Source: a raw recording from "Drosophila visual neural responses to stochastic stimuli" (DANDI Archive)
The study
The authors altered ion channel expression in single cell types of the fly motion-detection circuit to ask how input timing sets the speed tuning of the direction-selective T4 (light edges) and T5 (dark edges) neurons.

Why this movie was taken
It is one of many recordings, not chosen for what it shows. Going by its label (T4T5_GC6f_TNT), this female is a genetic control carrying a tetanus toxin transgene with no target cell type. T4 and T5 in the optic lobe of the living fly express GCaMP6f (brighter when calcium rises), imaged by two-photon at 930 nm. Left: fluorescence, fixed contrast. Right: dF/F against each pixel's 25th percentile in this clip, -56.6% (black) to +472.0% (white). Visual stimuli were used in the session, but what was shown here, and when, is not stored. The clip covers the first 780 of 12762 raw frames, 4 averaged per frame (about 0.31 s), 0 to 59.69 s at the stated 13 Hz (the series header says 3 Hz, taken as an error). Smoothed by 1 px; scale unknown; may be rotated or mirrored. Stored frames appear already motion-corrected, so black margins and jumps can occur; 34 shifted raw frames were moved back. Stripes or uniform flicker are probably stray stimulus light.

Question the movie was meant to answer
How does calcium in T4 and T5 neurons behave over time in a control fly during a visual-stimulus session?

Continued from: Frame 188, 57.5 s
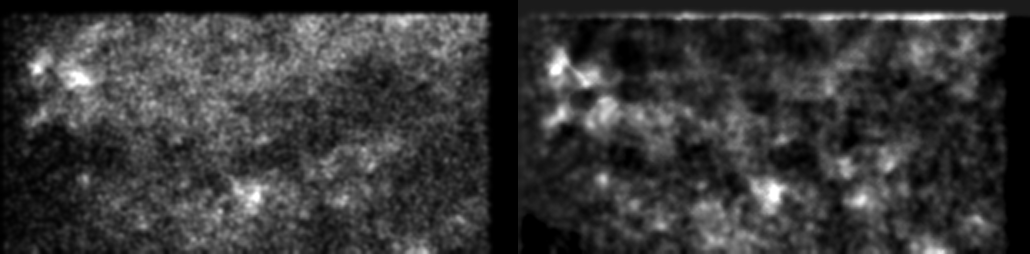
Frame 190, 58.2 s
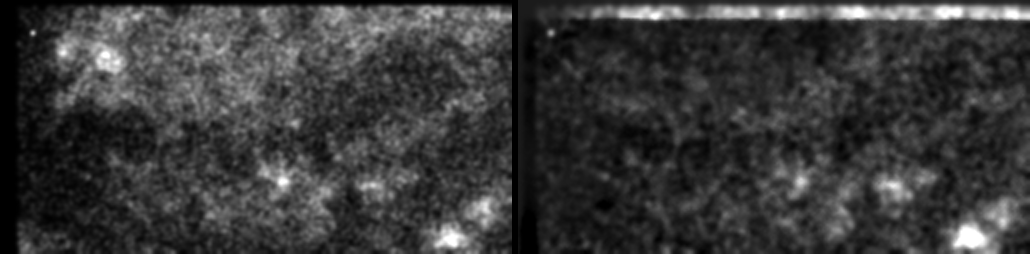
The brain returns to near its usual position by 58.2 s, which separates displacement from calcium. The bright cluster keeps its fluorescence, but its strong dF/F collapses to background in a single step, so that signal was almost entirely bright processes lying over dim baseline pixels. In contrast, the patch below the upper band, its neighbour toward the field edge and a pair of groups at the lower corner by that edge move with the tissue, keep their spacing and stay raised in dF/F. This favours calcium in these T4/T5 processes.

Activity now centres on the corner pair. Its upper member brightens clearly between 57.5 and 57.8 s with little displacement, probably a real calcium rise, while the lower one was partly outside the image, so its gain is less certain. The patch below the band weakens as its neighbour and the corner pair hold or rise. Activity has thus moved toward the field edge for the third time in this form, after 7.7 to 9.8 and 32.3 to 33.2 s, at intervals close to 24.6 s. A repeating stimulus explains this better than independent spontaneous events, even though the groups overlap in time.

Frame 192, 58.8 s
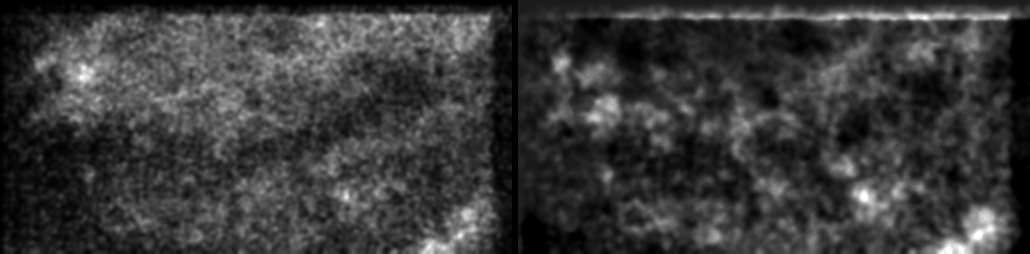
Calcium activity in T4/T5 becomes concentrated near the field edge while the patch below the upper band recovers, and then the brain moves again. At 58.5 s the upper member of the corner pair brightens strongly in fluorescence and dF/F, although neither it nor the bright cluster is displaced sideways. This fits renewed calcium entry in those processes, although a small change in depth is possible. The patch below the band loses its bright core at the same time and has fallen to about +60% by 58.8 s, from about +170% at its height, while its neighbour toward the edge holds near +180%. This graded hand-over is what successive retinotopic inputs would produce as the wave of drive passes toward the edge.

At 58.8 s the cluster, the neighbour and the corner pair shift together, leaving an empty margin at the field edge. The mottled dF/F around the cluster and along the upper band is therefore probably displaced, unevenly labelled neuropil. The corner pair also looks dimmer in fluorescence, but calcium decay cannot be separated from focus change or loss across the lower border.

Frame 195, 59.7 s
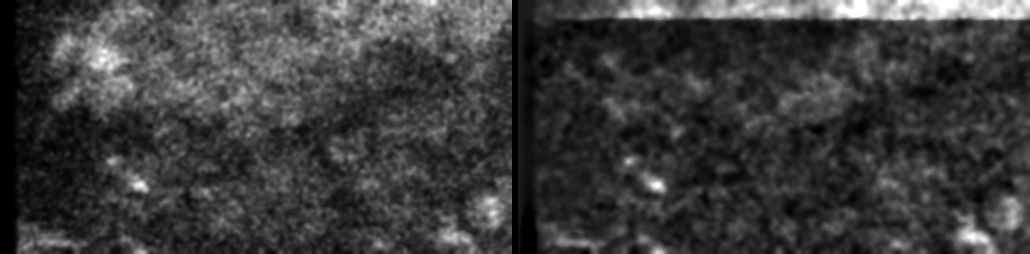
The brain holds its displaced position until about 59.4 s, then returns near its usual place by 59.7 s. The strong dF/F around the bright cluster and along the upper band's inner margin persists while the tissue is shifted and collapses on return, although the cluster stays bright in fluorescence. This confirms displaced, indicator-rich processes rather than a calcium response there.

The wave near the field edge is now fading: the corner pair keeps its spacing and remains active but below its 58.5 s peak, and its neighbour falls from about +190% at 59.1 s to +80% at 59.7 s, as expected when the drive has passed and calcium is cleared.

Calcium probably rises on the far side of the neuropil instead. Two compact profiles below the cluster, perhaps varicosities or neurite cross-sections, stay high in dF/F as the tissue returns; one is faint from 58.8 s, and the other appears at 59.4 s and becomes the brightest spot in this neuropil at 59.7 s. The thin process in the lower corner also brightens at 59.7 s. That corner was active as the 11.1 s wave toward the edge began, so a new sweep may be starting, but the clip ends here, a depth change may sharpen the profiles, and isolated local activity is equally possible.

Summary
T4 and T5 neurons compute the direction of light-edge and dark-edge motion; from other work, preferred motion depolarizes them and calcium enters, which GCaMP6f reports. Their tetanus toxin transgene has no driver, so transmission should be intact. In this clip most T4/T5 neuropil rests near baseline between ordered waves of calcium through neighbouring groups of processes. Waves run toward the field edge at 6.5 to 9.8, 11.1 to 12.9, 23.1 to 24.6, 32.0 to 33.2 and 56.9 to 58.5 s, and away from it at 34.2 to 36.0 and 46.5 to 48.3 s. Overall activity repeats about every 24.6 s, often in the same processes. Local, unordered events fill 25 to 31.7 and 48.9 to 56.6 s, and the neuropil is silent at 13.2 to 23 and 39.7 to 46.2 s. Groups stay active from about half a second to four seconds. The bright cluster is probably dense indicator or high resting calcium, since its dF/F rises only with displacement, at 0.0, 37.2 to 38.2 and after 57.2 s.

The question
The movie answers it in good part. Calcium in control T4/T5 processes is local and transient, and much of it is probably visually driven: ordered waves recur with the same period, and in another control of this genotype clear waves occur at 11 to 14, 23 to 26, 33 to 36 and 46 to 48 s, also reversing between the first and second pair. Faint background in the dimmest tissue rises around 8 to 14 and 32 to 38 s and falls at about 21 to 25 and 45 to 50 s, in this and three other control flies. If this is stray stimulus light, light edges probably cross in the rising phases and dark edges in the falling ones, with bright static screens during the silences. The stimulus itself is not stored, so this remains an inference, and the local events may include spontaneous activity. The clip cannot show direction selectivity or speed tuning, and T4, T5 and layers are not separated anatomically. Movement weakens the 37.2 to 38.5 and 57.2 to 59.7 s evidence. Without flies with altered inputs, there is no genotype comparison.

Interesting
1. Two waves reverse direction one cycle later: 11.1 to 12.9 s toward the edge against 34.2 to 36.0 s away from it, and 23.1 to 24.6 against 46.5 to 48.3 s. Opposite edge motion would probably recruit T4 in the first pair and T5 in the second, through subtypes with opposite preferred directions. Confidence is high in the order, moderate in visual drive, low in the cell types. Recovered stimulus times, and imaging identified layers or T4 and T5 separately, would test this.

2. Some groups stay raised for two to four seconds (8.6 to 10.8, 32.6 to 34.8 and 52.6 to 56.9 s), while others halve within 0.6 to 0.9 s or less. Prolonged or repeated drive, or different calcium handling between compartments, could explain this. Confidence is low to moderate because depth may change. Brief identical stimuli with a calcium-insensitive reference fluorophore, plus voltage imaging, would separate these.

3. Large brain movements accompany the last wave but also come after the 34.2 to 36.0 s sweep, just before a long silence. The last wave arrives on the 24.6 s schedule, so movement is unlikely to be its trigger, though the fly's state could alter its strength; in other work, locomotion raises the motion responses of lobula plate tangential cells (PMC3810598). Confidence is very low. Simultaneous behaviour recording and volumetric imaging, in darkness and with stimuli, would test it.

